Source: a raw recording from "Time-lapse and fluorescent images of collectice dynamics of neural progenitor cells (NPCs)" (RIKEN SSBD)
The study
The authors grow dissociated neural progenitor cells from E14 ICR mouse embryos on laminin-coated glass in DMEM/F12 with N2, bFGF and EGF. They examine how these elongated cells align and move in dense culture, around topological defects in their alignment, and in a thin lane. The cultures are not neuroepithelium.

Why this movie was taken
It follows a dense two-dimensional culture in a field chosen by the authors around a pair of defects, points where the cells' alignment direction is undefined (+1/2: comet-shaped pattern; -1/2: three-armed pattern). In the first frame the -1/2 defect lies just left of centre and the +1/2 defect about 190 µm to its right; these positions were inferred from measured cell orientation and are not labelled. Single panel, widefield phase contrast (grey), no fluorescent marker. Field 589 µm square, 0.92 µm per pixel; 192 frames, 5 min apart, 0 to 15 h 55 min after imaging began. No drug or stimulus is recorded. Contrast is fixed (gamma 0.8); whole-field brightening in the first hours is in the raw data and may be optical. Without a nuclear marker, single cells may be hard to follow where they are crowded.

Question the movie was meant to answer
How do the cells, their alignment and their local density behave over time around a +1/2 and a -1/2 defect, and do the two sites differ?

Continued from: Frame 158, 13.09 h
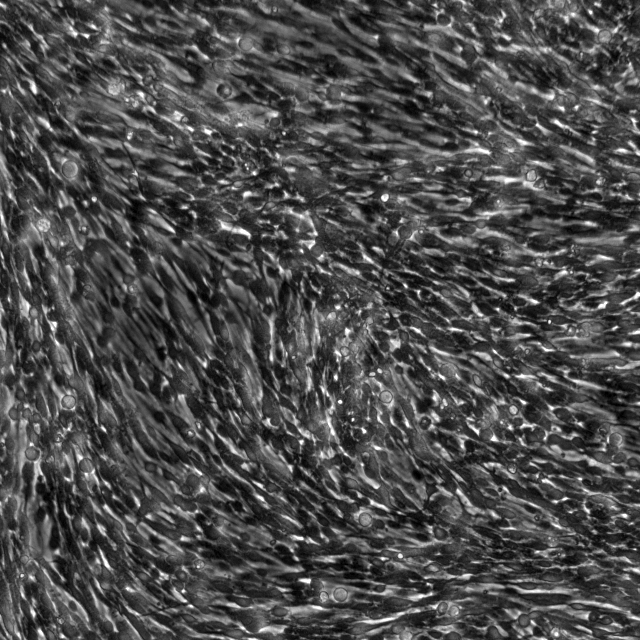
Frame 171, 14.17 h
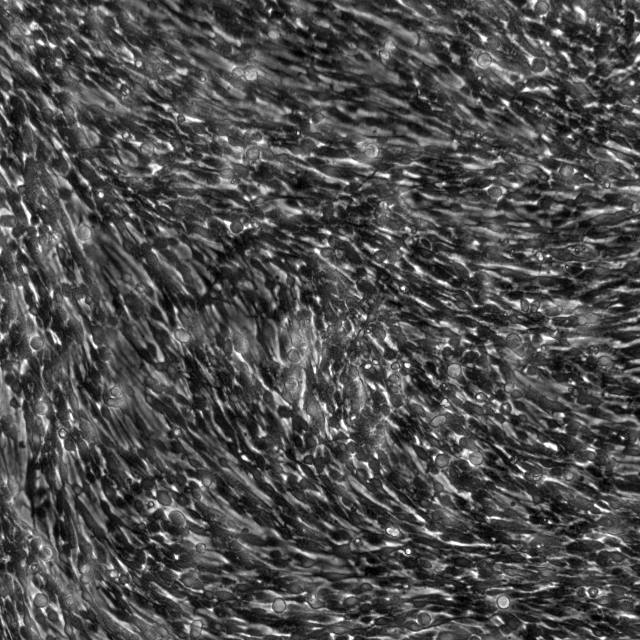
The cells confine the remaining misalignment to a smaller pocket, and the last small-scale traces of the defect pair disappear. After about 13.4 h, measured alignment contains no defect here even at nearly single-cell scale. The band of compact, mixed-orientation bodies above the column gives way by about 13.7 h to oblique spindles that run almost continuously from the upper domain into the right flank. Contact guidance from the ordered cells on either side probably recruits these bodies.

The steep column persists beneath, but it is a local tilt within continuous alignment. It looks shorter, starting farther toward the former tail, with compact, bright-edged bodies along its tail side. Thin dark processes still cross the alignment above it, perhaps where cells overlap.

Aligned spindles still cover the former gap at the -1/2 site, so both sites are now dense and the early contrast between them has largely gone. Round cells remain scattered across the sheet, including within the column, without marking either site.

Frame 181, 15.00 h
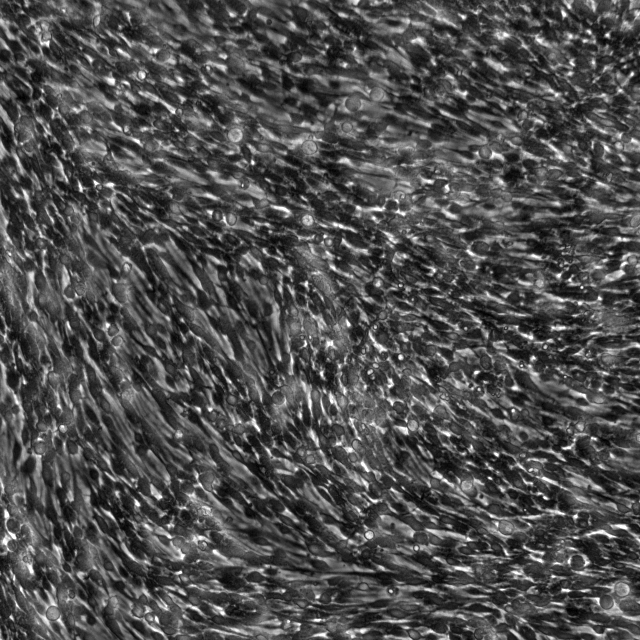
Cells on the side of the pocket facing the former -1/2 gap form a more coherent flank. Between about 14.6 and 15.0 h, long, steep, parallel spindles replace mixed bodies there and run from the left domain almost to the column, probably through sliding and contact guidance. The column itself loses definition as its long cells give way to shorter, steep bodies. Beside and below it, compact, bright-edged bodies persist where the steep flank meets shallower cells on the right. The turn between these directions is now gradual in the measured alignment, so the pocket is a patch of local disorder and not a surviving +1/2 core.

Compact, bright-edged cells also cluster where the left domain curves into the lower one, most clearly near 14.6 h, and are less distinct by 15.0 h. Such shortening is not local: since about 13 h, bodies have become shorter along their axes across the sheet, with little change in width. Rising crowding as cells divide is one likely cause, and general contraction or changing culture conditions are others. The former gap stays covered, leaving no clear density contrast between the sites.

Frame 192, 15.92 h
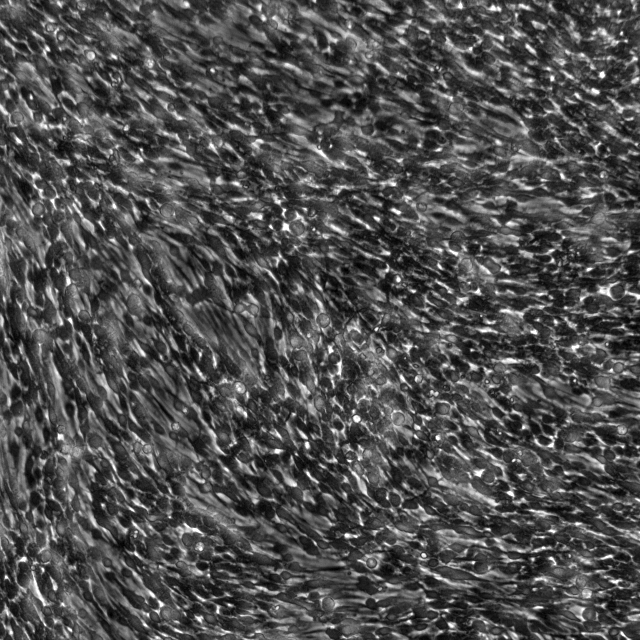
As the movie ends, cells across the sheet are shortening again while the leftover pocket breaks up. Their extent along the local axis has fallen by about a fifth from its longest, at 7 to 8 h, in every domain, and neighbours are less uniformly aligned, although width has hardly changed. The gradual onset differs from the abrupt early shortening. Crowding through division probably contributes; contraction, overlap in layers or worsening conditions are possible.

In the pocket, steep, bright-edged bodies still line up until about 15.6 h; by 15.75 to 15.9 h polygonal and rounded cells mostly replace them, between the steep left flank and the shallower cells on the right. Crowding, tilting or mitotic rounding could contribute. Around the pocket, oblique spindles remain continuous from the upper domain into the right flank, and no +1/2 or -1/2 defect has re-formed. The disorder is therefore left in cell shape, not in the larger alignment pattern. A compact cluster with rounded cells also forms above the pocket by 15.5 h and persists.

Aligned spindles still cover the former -1/2 gap. Over the movie, sparse cover there lasted for hours and disappeared as the +1/2 defect arrived and the pair cancelled. Division occurred widely, and net inflow was not shown.

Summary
Neural progenitors crawl along their long axes on laminin, and contact steers neighbours parallel, giving the sheet nematic order with mismatches where domains meet. Within the first 0.4 h, at least fifteen round cells divided nearly together while cells everywhere shortened; spindle shape recovered by about 5 to 6 h. At the -1/2 site, flat, thinly covered ground formed a clear triangle by 5.08 h, was still open at 8.84 h, and was crossed by aligned spindles by about 11.25 h. At the +1/2 site, compact bodies persisted while local order came and went: a fan at 5.1 h, a hairpin at 5.7 h, disorder at 6.6 and 8.8 h. Until about 8.3 h the defects stayed roughly 150 to 160 µm apart, apart from early fluctuations. The +1/2 defect then moved head-first, reaching about 65 to 75 µm by 10.3 h, while the -1/2 defect hardly moved. By about 11.5 h measured alignment over groups of cells held no central defect; brief or very small pairs flickered until about 13.4 h, then none. A pocket of short, misaligned cells outlived the pair but was not a defect. From about 13 h cells again shortened across the sheet. Round cells became touching pairs in many places, consistent with widespread division, and daughters soon rejoined the aligned sheet.

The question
The movie answers partly. The sites differ in motion and fate: the -1/2 defect stayed in place with a long-lived three-armed junction, whereas the +1/2 core repeatedly reorganised, then travelled to it, and the two cancelled. For the first 9 to 10 h the -1/2 junction was thinly covered while bodies were packed around the +1/2 core; after cancellation that contrast was gone. Packing at the +1/2 core was not clearly greater than in the well-aligned lower domain, so the firmer density result is sparse cover at -1/2. Other work describes flow in these extensile cultures from the +1/2 tail to the core, with accumulation and later extrusion in extensile layers [PMC10019763]. From about 8.5 to 11.3 h cells here did drift from tail toward head at roughly 10 to 16 µm/h, but average flow into the +1/2 site or out of the -1/2 site was no stronger than around other places in the sheet. Accumulation by inflow is therefore unproven in this single field. Cell shape, overlap and division also affect apparent packing.

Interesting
1. The +1/2 defect closed roughly 80 to 90 µm in about 2 h, faster than the cells drifted, so reorientation must do much of the work. Head-first motion fits self-propulsion in an extensile sheet, and theory gives an isolated -1/2 defect no self-propulsion [PMC9929493]; attraction between opposite defects could add to it. In contractile myoblast layers, +1/2 defects mostly move tail-first [PMC10019763]. Drift near the core ran the other way at 5 to 6.5 h, so why it reversed is open. Confidence is high for approach and cancellation, low for cause. Many pairs, isolated +1/2 defects and myosin inhibition would separate the causes.

2. The early division burst and the sheet-wide shortening coincided, which suggests one shared trigger, such as recovery from handling, temperature or osmotic change. Confidence is high for the divisions and moderate for the shortening, since focus may exaggerate it; the trigger is a guess. Controlled temperature and osmolarity steps with a nuclear and a membrane label would test it. The later, slower shortening may instead reflect crowding.

3. Long, thin processes span the -1/2 gap (5.08 h) and later cross the +1/2 alignment. They may be overlapping progenitor processes or neurites of differentiating cells that ignore local guidance. Confidence is high that they are present but low on identity. Sparse membrane labelling, confocal sections, and nestin and βIII-tubulin staining would distinguish these.

